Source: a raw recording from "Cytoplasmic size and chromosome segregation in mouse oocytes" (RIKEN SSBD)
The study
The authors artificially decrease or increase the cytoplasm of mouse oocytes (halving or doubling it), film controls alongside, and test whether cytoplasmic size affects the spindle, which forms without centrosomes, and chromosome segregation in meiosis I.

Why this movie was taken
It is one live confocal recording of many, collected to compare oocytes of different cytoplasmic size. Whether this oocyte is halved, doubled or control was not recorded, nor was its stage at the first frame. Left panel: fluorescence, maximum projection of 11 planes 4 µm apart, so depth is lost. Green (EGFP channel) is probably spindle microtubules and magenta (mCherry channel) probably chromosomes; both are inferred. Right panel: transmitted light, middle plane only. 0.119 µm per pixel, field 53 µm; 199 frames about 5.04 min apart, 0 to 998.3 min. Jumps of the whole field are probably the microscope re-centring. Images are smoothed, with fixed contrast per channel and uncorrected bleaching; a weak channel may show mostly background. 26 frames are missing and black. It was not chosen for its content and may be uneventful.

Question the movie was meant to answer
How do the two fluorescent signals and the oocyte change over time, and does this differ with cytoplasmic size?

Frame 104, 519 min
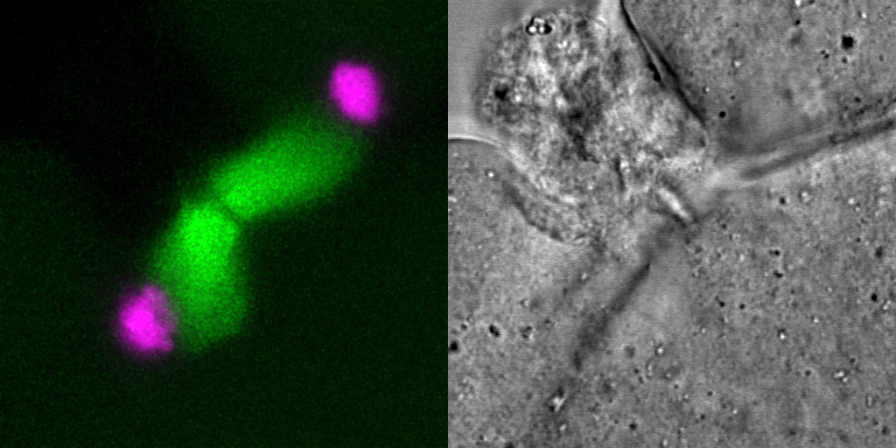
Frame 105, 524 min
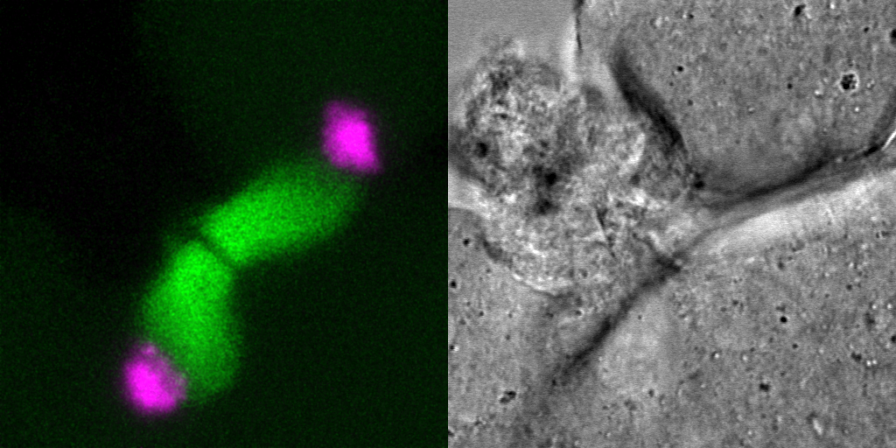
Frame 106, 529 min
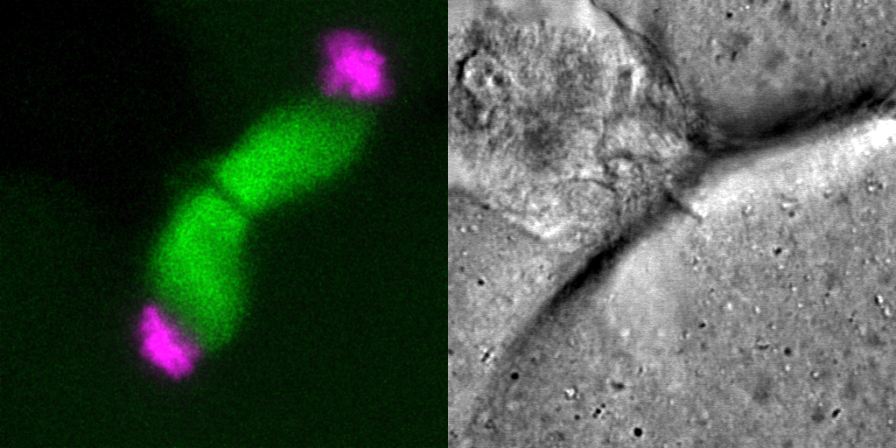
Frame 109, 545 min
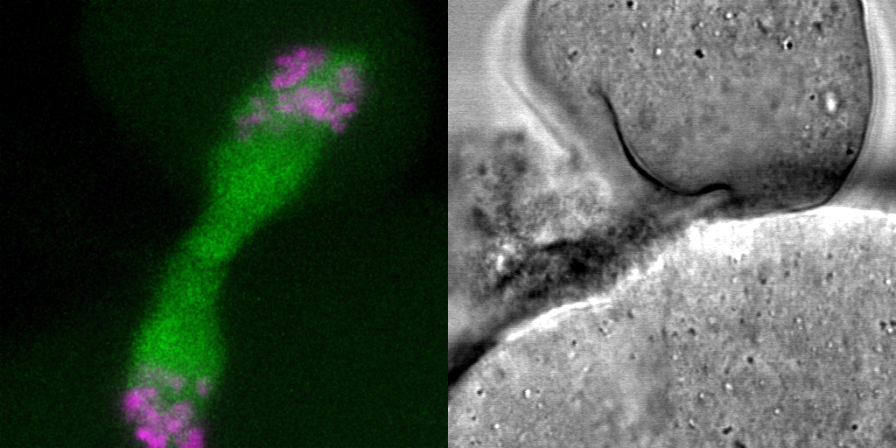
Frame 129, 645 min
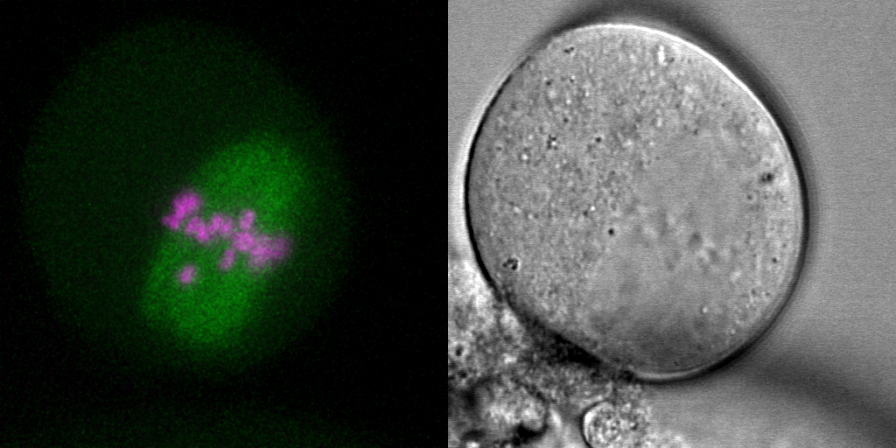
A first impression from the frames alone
The polar body appears to build its meiosis II spindle from the leftover anaphase I half-array, and its stragglers all sit at the old bridge side. Seen: at 545 min the lobe's chromosomes loosen while a dense microtubule array still runs from them into the neck. By 570 min a bipolar spindle stands in the same place, with no sampled frame showing the array lost and regrown from a ball, unlike meiosis I (81–146 min). At 570 min three or four bodies lie toward the pole facing the main cell and the old bridge, with at most marginal ones at the other pole. At 595 min two remain there, at 625 min one, and at 645 min one is approaching the plate. Inference: the residual half-array may become one half of the new spindle while the outer half forms afresh around chromatin. That would explain both the speed (about 45 min from loosening to a band, against hours in meiosis I) and the one-sided stragglers. The Prc1-rich cytoplasm explanation in the notes does not by itself predict a side.

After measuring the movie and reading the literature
Old half-spindle persists into one polar body's spindle
In one of six daughter cells followed in three movies of mouse egg cells, an unusually large polar body, the microtubules left over from the first division did not fade but became one side of its next spindle, and its late chromosomes sat on that side; in the other five the signal fell to about 54-61% first.

After the first meiotic division a mouse oocyte builds a second spindle almost at once. The proposal was that the polar body here reuses the microtubules left between the separated chromosomes. Two limits come first. The test that would prove it, marking old tubulin and following it, cannot be made on this recording. And the pattern did not repeat: it holds in one of six daughter cells, from three movies that reach meiosis II.

In that one polar body the observation is firm. No frame is missing from 524 to 560 min. Its microtubule signal never falls below 0.93 of its first value, whereas the other five daughters fall to 0.54-0.61, so the same measure does detect loss. The share beyond the chromatin rises from 0 to 43% while the neck end empties, and the outer edge advances about 13 um in 10 min past nearly stationary chromatin. Meiosis I in the same cell starts from almost nothing and passes through a ball. The bridge-side half therefore continues, as a structure, from the old array. Polymer continuity is untested: balanced loss and growth would look the same at 5 min sampling.

The stragglers of this polar body are one-sided. From frame 111 the outer quarter is empty at every detection threshold, while the bridge quarter usually holds one to three bodies. They entered the old array after loosening, because all chromatin lay about 17 um from the neck at 540 min. Microtubules standing on one side only would explain this, but that is inference from one cell. The sister set, which looked similar by eye, gave three outer and two bridge spots in its one unclipped late frame, so it does not support a rule.

Reuse does not explain the speed. The oocytes of L11 and L44 dipped and turned, yet were about as quick, and fast assembly in meiosis II is published for mouse (PMC7253481).

Why this polar body differs is unknown. It is about 40 um wide, against 20 um in L11, but its sister had a half-array of similar length and still dipped to 0.60, so array length alone is not enough.

The maximum projection makes angles and sides approximate and could hide an outer straggler; it would not readily create a smooth eight-frame shift with a constant sum.

Reuse of the anaphase I spindle is known in Drosophila oocytes (PMC3022845). What remains is a single mouse case after cytokinesis. The source paper and a 2007 mouse study could not be read, so novelty is provisional.

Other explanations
(a) New chromatin-driven assembly in a cytoplasm rich in spindle-building factors, overlapping with loss of the old array. For: outer half forms at the chromatin; the five other daughters dip, and the L11 oocyte, L44 oocyte and main oocyte then rise. Against in this PB: no dip, halves never separate. About 45% as to which polymers build the bridge half; untested. 
(b) Chance or ordinary late congression sets the straggler side. For: one scored PB, sister mixed, outliers up to 15 um published as normal (PMC6680117). Against: outer quarter empty throughout. About 45%. 
(c) Chromosomes left lagging in the midzone. Against: none there in frames 103-108. Under 5%. 
(d) Artefact. The maximum projection could make separate arrays overlap, hide an end-on straggler, or shorten a tilted axis, so angles and sides are projected ones; green sums are of brightest planes, not total polymer. Projection could not easily produce a smooth shift through eight consecutive frames with constant sum. Smoothing and fixed contrast do not vary in time; no missing or duplicated frames here. Under 5% for continuity, about 10% for one-sidedness. 
(e) Special geometry: PB about 39-40 um wide against about 20 um in L11, longer half-arrays. It may explain why this PB differs, but its own sister, with a half-array of similar length, dipped to 0.60, which speaks against array length alone. About 35%, inferred.

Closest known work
Nearest: PMC3022845 (opened; Drosophila oocytes) states, citing earlier work, that the meiosis II spindle forms by reorganisation of the anaphase I spindle without its disassembly. Same: direct reuse of the array. Differs: fly, two tandem spindles in one cytoplasm, new poles at the centre. Left as new: one mouse polar body, after cytokinesis, with a cleared neck end and bridge-sided stragglers. 
PMC7253481 (opened; mouse, EGFP-Map4): bipolar-shaped meiosis II spindle within 0.1 +/- 0.1 h of meiosis II entry, against 3.4 +/- 1.3 h in meiosis I, ascribed to upregulated factors including Prc1. Same: speed. Differs: passages read do not discuss reuse of the half-array, its side, or polar bodies. 
PMC6680117 (opened; mouse chromosomes): interkinesis 40 +/- 7 min, congression 70 +/- 20 min, outliers to 15 um. Same: transient outliers. Differs: no live microtubules; no bridge side in the passages read. 
Schuh and Ellenberg 2007, cited in PMC3022845, not opened; it may show the transition.

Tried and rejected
Automatic neck finding failed in many frames before cytokinesis; those splits were dropped and hand-set necks used for all three movies. Reuse as the cause of speed was tested against the L11 and L44 oocytes and rejected. A side bias shared by the sister set was tested with lower detection thresholds and not upheld. Spot counts merge plate chromosomes and are not chromosome numbers. Retaining a half-array as a general rule was rejected: 5 of 6 daughters dip to 0.54-0.61. Otsu areas of a check are a rough check only.

